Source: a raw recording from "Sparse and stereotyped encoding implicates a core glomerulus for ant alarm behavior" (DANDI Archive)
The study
The authors image odour-evoked calcium signals in olfactory sensory neuron axons, which end in the glomeruli of the antennal lobe. They ask how alarm pheromones are represented across glomeruli and how alike this is between individuals. Alarm pheromones, general odorants and a paraffin oil control were tested.

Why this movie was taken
It is one of many recordings, from the bilateral imaging set. A live Ooceraea biroi worker, 91 days into adulthood (line B; ie1-DsRed, ObirOrco-QF2, 15xQUAS-GCaMP6s), received 48% 4-methyl-3-hexanol, an alarm pheromone, from 2.3 to 7.3 s. GCaMP6s brightens as calcium rises. Both antennal lobes are in view, one above the other; right is anterior. Left panel: fluorescence, dim planes brightened, fixed contrast. Right panel: largest rise among planes over the first two volumes, black 0% or less to white +265%; falls are not shown, and movement or depth drift can cause speckle, patches or bright edges. 40 frames, 0 to 47.18 s, about 1.2 s apart; 0.77 µm per pixel. Each is a maximum projection of 8 of 33 planes (35-140 µm deep), so depth is lost. Sideways shifts were cancelled per plane; bleaching was not corrected.

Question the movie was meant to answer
Does fluorescence in either antennal lobe change around the odour pulse, and if so where, when, and how do the two lobes compare?

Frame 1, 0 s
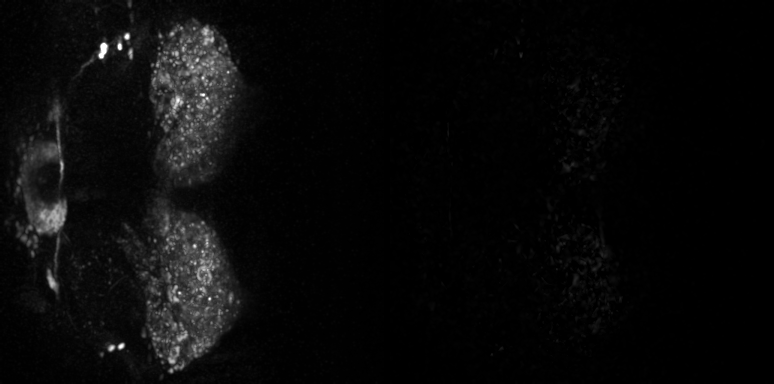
In each antennal lobe, axons of olfactory sensory neurons from the antenna end in glomeruli, small balls of neuropil where they synapse onto projection neurons and local interneurons. In insects generally, neurons expressing the same odorant receptor, paired with the co-receptor Orco, converge on the same glomerulus, so an odour is represented by which glomeruli become active; clonal raider ants have about 500 [PMC11265976]. Orco-QF2 drives GCaMP6s in these neurons, so odour-gated current and spiking should raise calcium in their axon terminals and brighten the matching glomeruli. The experiment asks which glomeruli 4-methyl-3-hexanol recruits, and whether left and right lobes agree.

The odour is still 2.3 s away, and the system is at rest. Both lobes show resting GCaMP6s fluorescence as densely packed grains, consistent with axon terminals and varicosities filling the neuropil, though projection through depth blurs glomerular borders. Behind them, a ring-like midline neuropil is also labelled, with a tract along its front and bright cell bodies to each side. It may be part of the central complex, which is not a target of sensory axons, but in another ant the central body is a short half-cylinder [PMC4316776], so its identity is a guess. The change map shows only faint speckle over both lobes; because this volume helps define the baseline, that near-blankness is partly built in and cannot rule out spontaneous activity.

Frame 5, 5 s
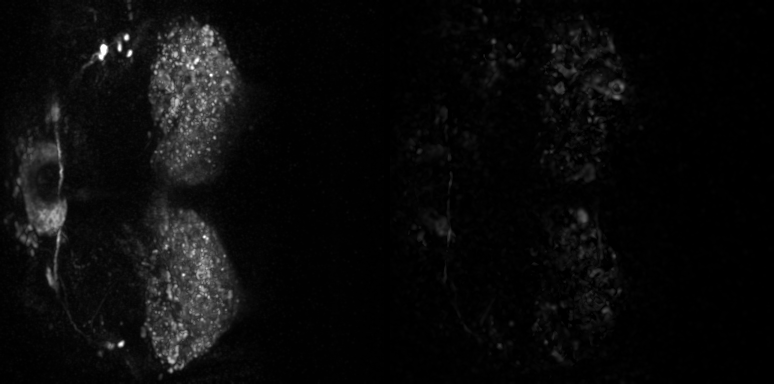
Some sensory axon terminals may be starting to respond, about 2.5 s into the pulse. No glomerulus-sized rise stands out in either lobe in the volume about 1.3 s after odour onset, but by 5 s compact patches appear: a ring-shaped one near the anterior edge of one lobe, far from the midline, and a rounded one beside the midline in the other. Their glomerulus-like size would fit receptor-specific axons admitting calcium together; in honeybees these axons end mainly in a glomerulus's outer rind, which could give a ring. The delay could reflect odour travel plus slow GCaMP6s kinetics.

The evidence is still weak. The grain pattern in both lobes changes in this same volume, and the central neuropil and its tract, which probably receive no sensory axons, also brighten in the map, so the brain has probably shifted in depth. A streak beside the midline and a small spot near the anterior edge of one lobe were already in the map by 2.4 s, at about the moment the valve opened and too early for a response. Both patches exceed the speckle elsewhere in the lobes. The midline patch has a faint partner in the other lobe, but it is no stronger than speckle and the ring has none, so matched recruitment is not yet shown. Persistence would favour calcium, though a lasting shift could persist too.

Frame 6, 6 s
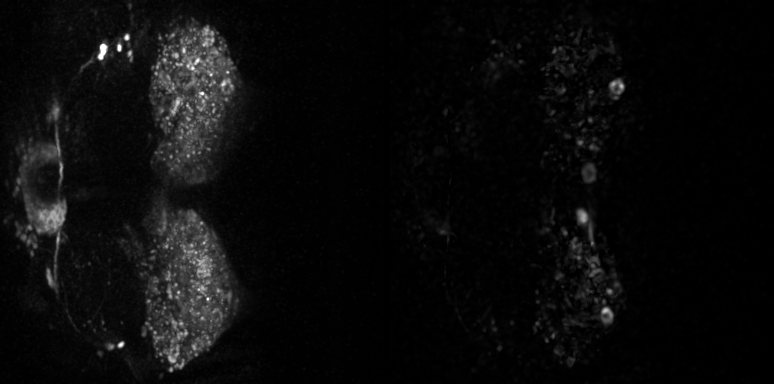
A small set of glomeruli is now responding in both lobes, about 3.7 s after onset with the odour still on. Each lobe has a ring-shaped rise near its anterior edge, far from the midline, and a rounded one beside the midline. These pair up roughly as mirror images, so the earlier mismatch probably reflected uneven early detection. Meanwhile the central neuropil and its tract have faded in the map, so brain movement alone no longer explains these rises, though grainy speckle remains in both lobes.

Axons sharing a receptor are probably admitting calcium together on each side, with a brighter rim and darker core fitting terminals in the glomerular rind. The midline response is stronger in one lobe than in its partner, roughly twofold, which could reflect odour access, depth or GCaMP6s level. The streak beside the stronger one was already present at 2 to 4 s, before any glomerulus responded, so it is probably a displaced edge or fibre bundle rather than newly active axons. Most glomeruli show no clear rise, suggesting sparse recruitment, although weak responses could be hidden.

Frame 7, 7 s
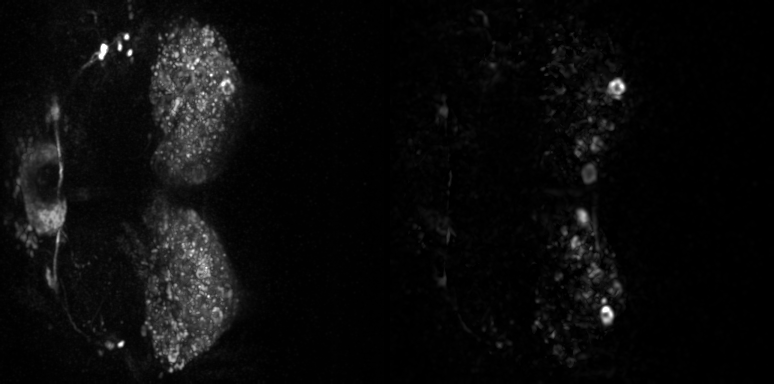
The responding glomeruli are all still building at the end of the pulse (about 5 s after onset). The ring-shaped glomerulus at the anterior edge of each lobe has nearly doubled its rise since 6 s, and the two now look similar in strength; their rims also stand out in the fluorescence itself. The midline pair has grown more slowly, by roughly a sixth in the stronger lobe and a third in the weaker, and keeps its left-right imbalance. So calcium is probably still accumulating in all four, or slow GCaMP6s is still catching up, with the midline pair having started its steep rise earlier relative to its size.

Each lobe also shows weaker, lumpy rises between these two sites, nearer the midline, which were only just detectable at 6 s. They lie in roughly mirrored positions, so additional, less sensitive receptor types may be joining. This is less secure, because the central tract and its side swellings have brightened again on both sides, suggesting renewed depth shift, although activity in those labelled neurons is possible. The stable, growing ring pair is hard to explain by movement, and most of each lobe still shows no clear response.

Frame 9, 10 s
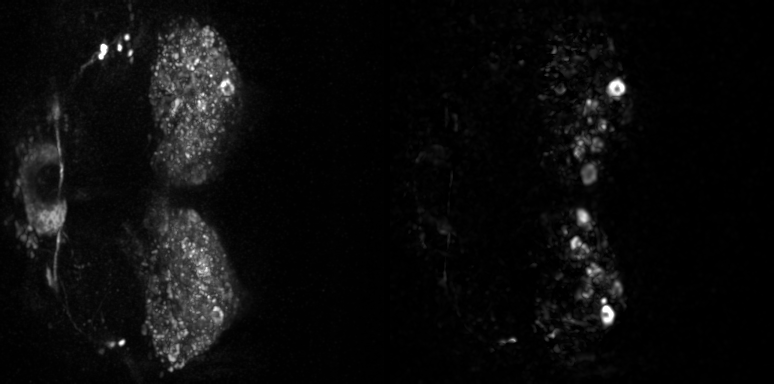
The responding sensory terminals have not begun to recover, although the pulse ended at 7.3 s. About 2.4 s later, the ring-shaped glomerulus at the anterior edge of each lobe is even stronger: its rim reaches the top of the map's scale, so further growth there may be hidden, and the rise now fills more of the dark core. The midline pair has grown too, by about 30% in the stronger lobe and 40% in the weaker since 7 s, so it was not at a plateau when the pulse ended, and it keeps its left-right imbalance. Continued firing, odour lingering near the antennae or slow calcium clearance could all outlast the pulse; the movie cannot separate them. GCaMP6s adds some lag.

The weaker rises between these sites have persisted and sharpened into several rounded patches in each lobe, while the side swellings of the central tract have faded. That strengthens the case for additional glomeruli responding, probably through other receptor types. The chains run roughly as mirror images, but one-to-one matches are uncertain, and patches in the lobe with the stronger midline response look somewhat brighter. Grainy speckle elsewhere still suggests some movement.

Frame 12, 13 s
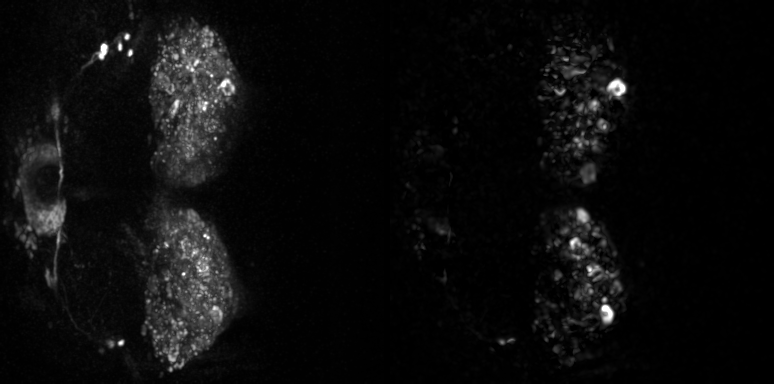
The sensory terminals in the strongest glomeruli remain active, or at least loaded with calcium, about 6 s after the pulse ended. The ring pair still reaches the top of the map's scale, which hides small changes, but the fluorescence itself shows one ring near its maximum and the other, in the lobe with the stronger midline response, about a sixth below its level at 11 s. That could be the start of recovery or a changed optical section. The midline pair also persists, with its left-right imbalance intact, and only the weaker partner may have dimmed slightly. Lingering odour, continued firing and slow clearance all remain possible.

At about 11 s, speckle was low while the chain of weaker patches between these sites stayed distinct in both lobes, which supports additional responding glomeruli. Then, by 12 s, fine grains and curved edges appeared abruptly across both lobes and have stayed. The fluorescence grain pattern changed in the same volume, so this is probably a depth shift rather than late recruitment of many receptor types, although some spread of activity cannot be excluded. The shift breaks up several weaker patches, so their apparent fading is not reliable evidence of recovery.

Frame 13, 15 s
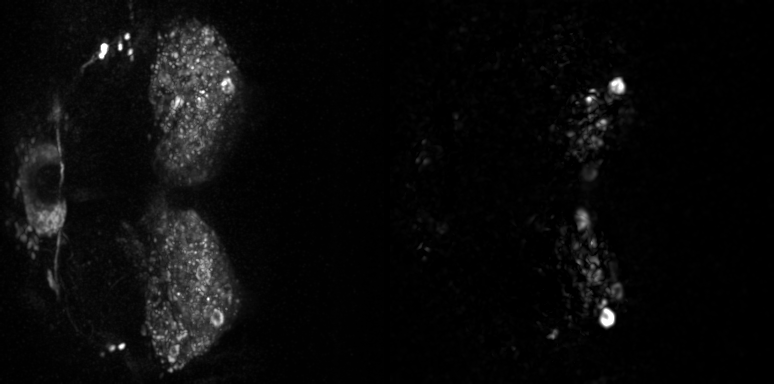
The two strongest glomeruli still hold a large calcium signal about 7 s after the pulse, while the midline pair may be starting to recover. The ring pair remains near the top of the map's scale on both sides. In one lobe the dark core has largely filled in, which may reflect a different optical section through the glomerulus as easily as calcium in deeper terminals. Both midline glomeruli are dimmer than at 13 s and keep their left-right imbalance. Faster calcium clearance or an earlier end to firing there would fit, but this volume also differs in depth, so one step is not proof.

The widespread grains and curved edges vanished from most of both lobes within one volume, as the fluorescence grain pattern changed again. That strongly supports the earlier reading of brain movement rather than late recruitment. What remains is an anterior band between the ring and midline sites in each lobe, where weaker glomeruli probably still respond, though its fine, broken texture suggests residual displacement.

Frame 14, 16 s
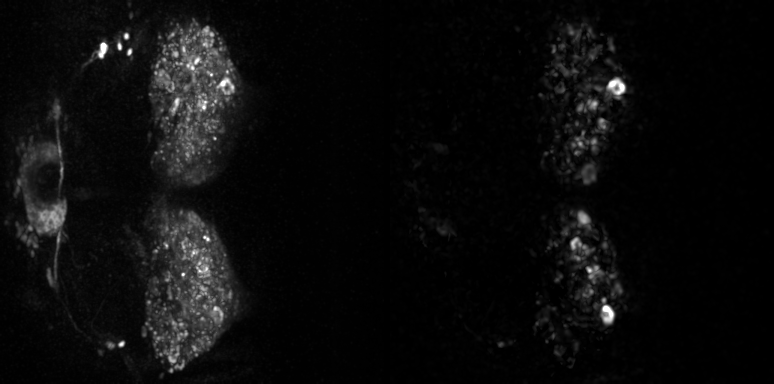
The responding sensory terminals still hold raised calcium about 8 s after the pulse, and the main change is probably in which depth of each glomerulus is sampled. The ring glomerulus whose core had filled in at 15 s shows a dark core again within one volume, while its rim stays near the top of the map's scale. That favours a changed optical section over calcium spreading into deeper terminals. Its partner looks smaller and somewhat less intense, perhaps early recovery, but the fluorescence grain pattern has shifted again too.

The weaker midline glomerulus is clearer than at 15 s, with a faint rim, and has regained almost its 13 s level, so most of its dip at 15 s was probably depth. The stronger one regained less and stays about a quarter below its 13 s level, so early recovery there remains possible. Between the ring and midline sites, several weaker glomeruli reappear as rounded patches in both lobes. Their return argues that they had been obscured by displacement rather than recovered. The fine grains extending across the rest of each lobe are probably movement again, not new recruitment.

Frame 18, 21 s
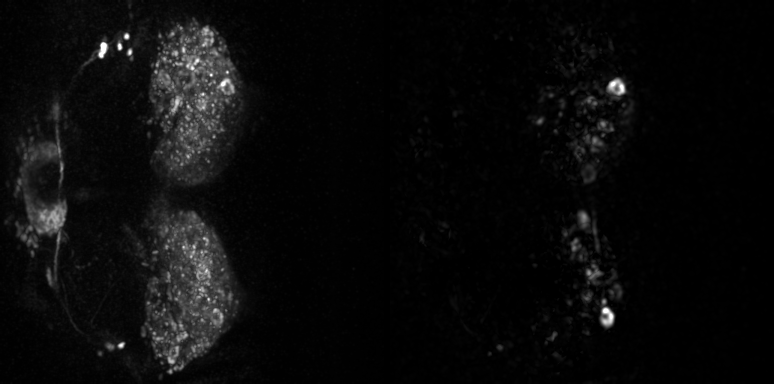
All the responding glomeruli are probably recovering slowly, the strongest pair included, about 13 s after the pulse. From 16 to 19 s the fluorescence grain pattern stayed nearly constant, so comparisons over those volumes are safer than earlier ones. In that time the patches between the ring and midline sites dimmed in both lobes without moving. The ring pair stayed near the top of the map's scale, which hides its decline, but its fluorescence rise fell by roughly a tenth in one lobe and a quarter in the other. The stronger midline glomerulus lost about a tenth and its weaker partner about a third. A gradual fall shared by so many glomeruli fits waning drive and calcium clearance; the rest of each lobe faded by only about 3%, so bleaching explains little of it.

At 21 s the grain pattern changed abruptly and many patches thinned or broke up together, and the stronger midline glomerulus dropped too, so this larger fall is probably a depth shift rather than sudden recovery. The streak beside that glomerulus returned in the same volume, as expected of a structure moving into the sampled depth.

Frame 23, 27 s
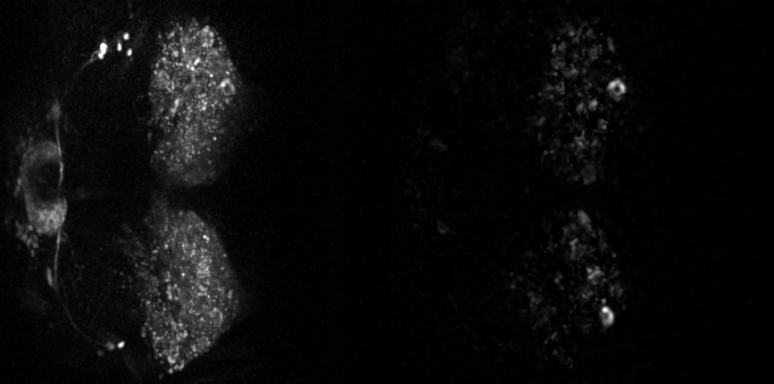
The strongest glomeruli have lost about half their peak signal, roughly 19 s after the pulse ended. In both lobes the ring glomerulus fell over several volumes from near the top of the map's scale to a dimmer rim around a darker core, yet it still stands out clearly. Calcium is probably being pumped out or buffered in these terminals as firing wanes, with any lingering odour slowing the decline. The similar time course on the two sides fits shared receptor input.

From 23 s the fluorescence grain pattern returned close to that of 19 s, so the grains that spread across both lobes are probably movement rather than new recruitment, and the two times can be compared at similar depth. Over that span the ring pair fell by about a third or a little more and the midline pair by about half; the stronger midline glomerulus still shows nearly twice its partner's rise. Most of the weaker glomeruli between the sites dimmed as well, by roughly a fifth to a half, so their recovery is real. The rest of each lobe lost only a few per cent, so bleaching explains little of it. The streak beside the stronger midline glomerulus vanished with the shift at 23 s, again favouring a displaced edge.

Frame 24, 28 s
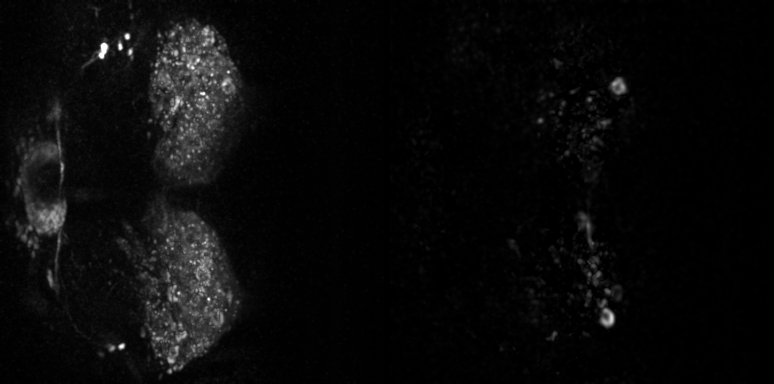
The ring glomeruli still hold raised calcium about 21 s after the pulse, while most of what changed in this volume is probably brain position. Grains scattered across both lobes at 27 s largely vanished in one step, as did faint patches over the central neuropil, and the fluorescence grain pattern changed too. This supports movement, not late recruitment, as the source of those grains. Both ring glomeruli survive the shift. One has a fuller, slightly dimmer profile and its partner changed little, so further recovery cannot be judged from this step.

The midline pair keeps a weak rise, still stronger in the same lobe. The streak beside that glomerulus has reappeared with the shift, again fitting a displaced edge or fibre bundle. Between the ring and midline sites only small, broken patches remain; the weaker glomeruli may be recovering, but the change in depth could equally hide them.

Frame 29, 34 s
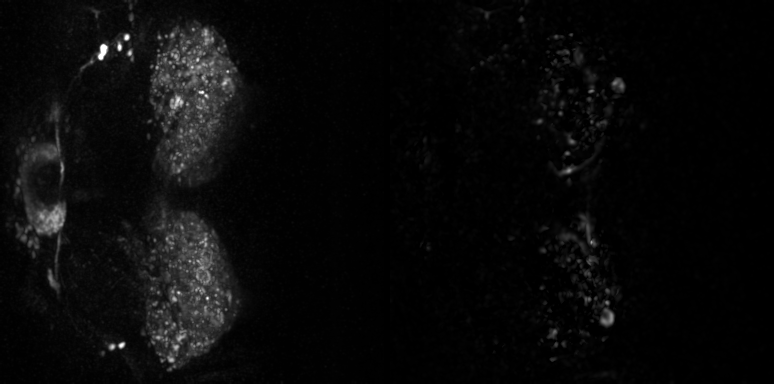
The ring glomeruli are still recovering, about 27 s after the pulse. Their rims fell by about 30% on both sides between 29 and 33 s, in several similar steps, and each glomerulus remains the clearest rise in its lobe, so their terminals probably still hold some extra calcium. The latest step, to smaller or blurrier profiles with less distinct cores, coincides with a new fluorescence grain pattern and a general dimming of both lobes, so part of it is probably depth and part may be bleaching.

The midline pair is now close to the limit of detection. Its weak partner is a faint smudge, and the stronger one is hard to separate from the neighbouring streak, which vanished around 30 to 31 s and then returned, again behaving like a structure moving in and out of depth.

At 34 s a curved band appears in one volume along the midline side of the lobe with the weaker midline response, and a shorter, fainter arc marks the midline side of the other lobe. Both follow the lobe border rather than a glomerulus, and a fibre running to cell bodies beside the first lobe also becomes more visible, so displacement is likelier than new odour-driven activity.

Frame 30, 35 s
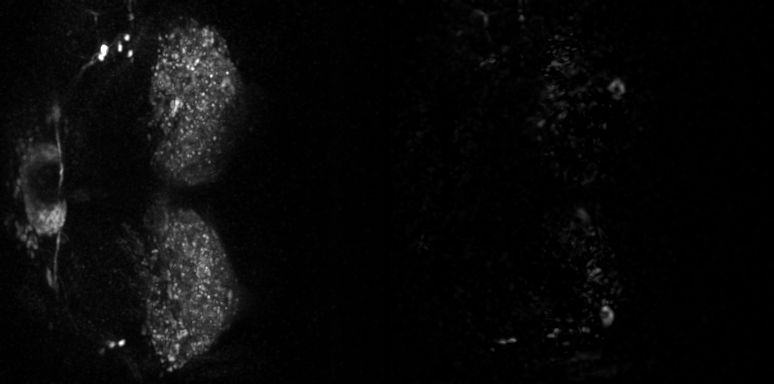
The ring glomeruli still hold some extra calcium about 28 s after the pulse, and most of what changed in this volume is probably brain position. Both show a rim around a dark core again, where at 34 s they looked fuller. Sensory terminals are unlikely to rearrange their calcium that way within a second, so the blurrier profiles then were probably a different optical section, not recovery.

The curved band along the midline side of one lobe has vanished after a single volume, and so has the streak beside the stronger midline glomerulus in the other. The fluorescence grain pattern changed too, supporting displacement for both. With the streak gone, the stronger midline glomerulus can be picked out as a faint rounded rise, while its partner is at most a barely visible outline, so the imbalance probably persists.

New dashes and outlines beside the lobes, near the labelled cell bodies, lie outside the glomeruli and fit movement rather than odour-driven activity.

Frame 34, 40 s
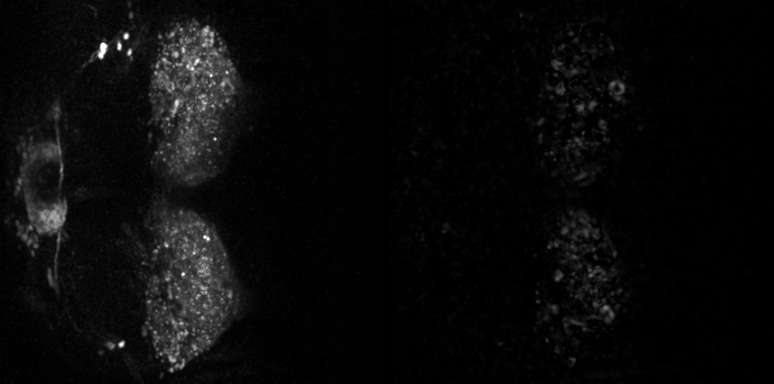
The ring glomeruli probably still hold some extra calcium about 33 s after the pulse, but a broader rise now surrounds them. Both stayed fairly steady to 38 s. By 40 s one keeps a clear rim and dark core, while its partner, in the lobe with the stronger midline response, has dimmed and broken up. That one-sided loss is more likely a changed optical section than faster recovery.

From 39 s, small rounded patches spread through both lobes, denser by 40 s. A late, widespread rise in sensory-terminal calcium would look like this, but movement is the likelier cause. The fluorescence grain pattern has returned close to that of 16 to 19 s, and the patches fall largely where they did at that depth before. In the lobe with the stronger midline response they also resemble the faint pattern at 1 s, before any odour. A few patches between the ring and midline sites may still be weak responders that have come back into the sampled depth. The dashes near the cell bodies vanished, returned and vanished again, also fitting movement. The midline pair cannot be separated from these patches, leaving its imbalance unreadable.

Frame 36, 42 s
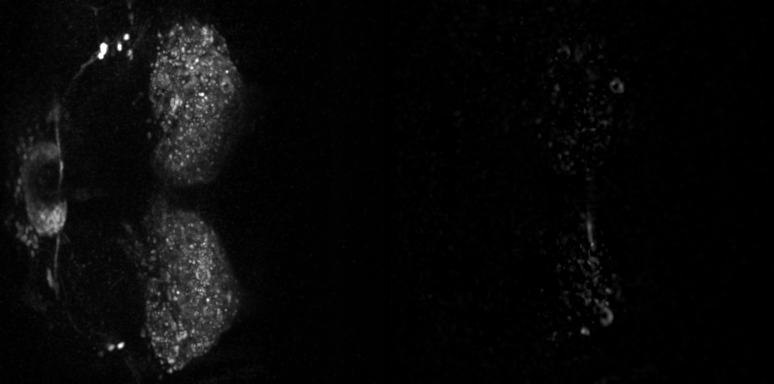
The ring glomeruli probably still hold some extra calcium about 35 s after the pulse, while the broad rise around them has collapsed. The rounded patches persisted in both lobes at 41 s, then gave way within one volume to sparser, finer grains as the fluorescence grain pattern changed. Terminals across so many glomeruli are unlikely to clear calcium together that abruptly, so the collapse supports brain movement over late, widespread activity.

The ring glomerulus that had broken up is again a clear, incomplete rim around a dark core, which supports a changed optical section rather than faster recovery on that side. Its partner keeps a complete rim, somewhat dimmer than at 40 s.

The streak beside the stronger midline glomerulus has returned with the shift and extends into the gap between the lobes, as it did at about 33 s. There are no glomeruli in that gap, so the streak is probably a displaced fibre bundle or tissue edge. It leaves the midline pair unreadable.

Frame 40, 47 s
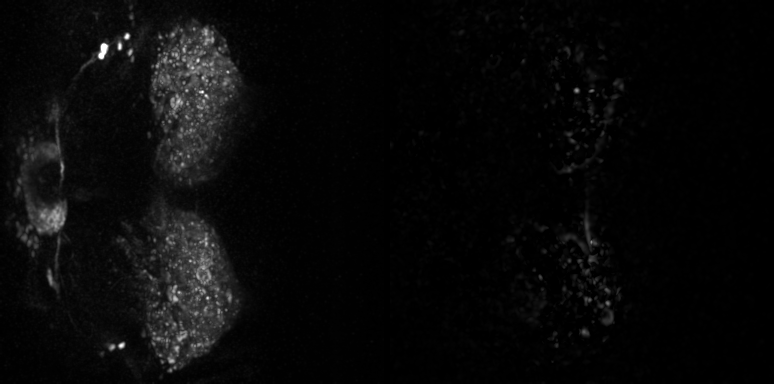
The ring glomeruli are close to losing a readable signal about 40 s after the pulse, with recovery, changing depth and some bleaching likely contributing; the rest of each lobe is by now about a sixth dimmer than at the start. In the lobe with the weaker midline response, the complete rim breaks up by 44 s and is a small, dim patch by 47 s. Its partner keeps a partial rim, so full return to rest is not shown on either side.

At 45 s the curved band returns along the midline side of the lobe with the weaker midline response, persists at 46 s, then fades, while the shorter arc on the midline side of the other lobe is back too. The bands trace lobe borders rather than glomeruli and first appeared with a similar shift at 34 s, so displacement is likelier than late firing. The streak persists, leaving the midline pair unreadable.

Overall, both lobes showed a sparse, roughly mirrored response that outlasted the pulse: strongest in the ring pair, unequal at the midline, with less certain glomeruli between them. One trial without a control cannot establish odour specificity.

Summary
Sensory neurons send axons from each antenna to the glomeruli of the antennal lobe, where GCaMP6s reports calcium in their terminals. In insects generally, neurons sharing a receptor converge on one glomerulus, so the set of active glomeruli represents the odour.

At 0 s, both lobes were at rest. Candidate rises appeared at 5 s, and by 6 s each lobe had a ring-shaped responding glomerulus at its anterior edge and a rounded one beside the midline. All kept building after the pulse ended at 7.3 s: the midline pair peaked around 10 s and the ring pair around 11 to 12 s, when the rims were at the top of the map's scale. Several weaker glomeruli between the two sites were clear at 10 s. From 16 to 19 s, at nearly constant depth, all of them were declining slowly. The ring pair was down to half its peak by about 27 to 28 s and barely readable by 47 s.

Prolonged firing, lingering odour and slow calcium clearance could all extend the signal. GCaMP6s itself adds little: indicators of this family lose calcium at about 1 to 5 per second in vitro [PMC5138832], far faster than this decline. Brain movement probably explains most of the abrupt grains, streaks and bands. Bleaching may explain a few per cent of the decline by 27 s, and up to about a sixth of the fluorescence by the end.

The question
Yes: fluorescence rises in both lobes after odour onset, and the movie answers the question well for where, less well for when. The ring glomerulus at each anterior edge, about 12 µm across, gives the clearest answer, visible on both sides from 6 s, strongest around 10 to 13 s and still raised at 34 s. The two sides are roughly mirrored, and similar in strength and time course in the map. The midline pair also responds on both sides but is nearly twice as strong in one lobe, and it falls to half somewhat sooner than the rings. Weaker glomeruli between these sites are best seen at 10 s; their one-to-one matching is uncertain. Exact onset and peak remain unclear because of sampling, the map's ceiling and depth shifts. One trial cannot show odour specificity. In recordings of other ants, made in one lobe, the same odour again raised a few anterior glomeruli for many seconds, while paraffin oil gave only brief, scattered patches and no sustained rise.

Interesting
1. The strongest glomeruli brighten as a rim around a darker core (10 s). Sensory terminals may occupy mainly the outer rind, with other neurites inside. I am fairly sure of the ring, less of its cause, since the core's appearance changed with depth. Anatomical z-stacks with synaptic and projection-neuron labels would test this.

2. The ring pair's signal outlasts the pulse by more than 20 s, which could prolong the alarm message to downstream neurons. Persistence is well supported: the strongest glomeruli of two other ants given the same odour also took until about 22 to 24 s to halve, and one given 3% until about 25 s, so a very high dose is not required. The mechanism is open. Measuring odour at the antenna, recording spikes, and comparing other odorants and pulse lengths would separate odour lingering, firing and calcium clearance.

3. A ring-like central neuropil, a tract and nearby cell bodies carry fluorescence, although sensory axons do not end there. The transgenes may be expressed in central neurons. Labelling is clear, but its identity is a guess and odour-driven activity there is unproven. Reporter-only ants, Orco staining and motion-corrected imaging would test this.

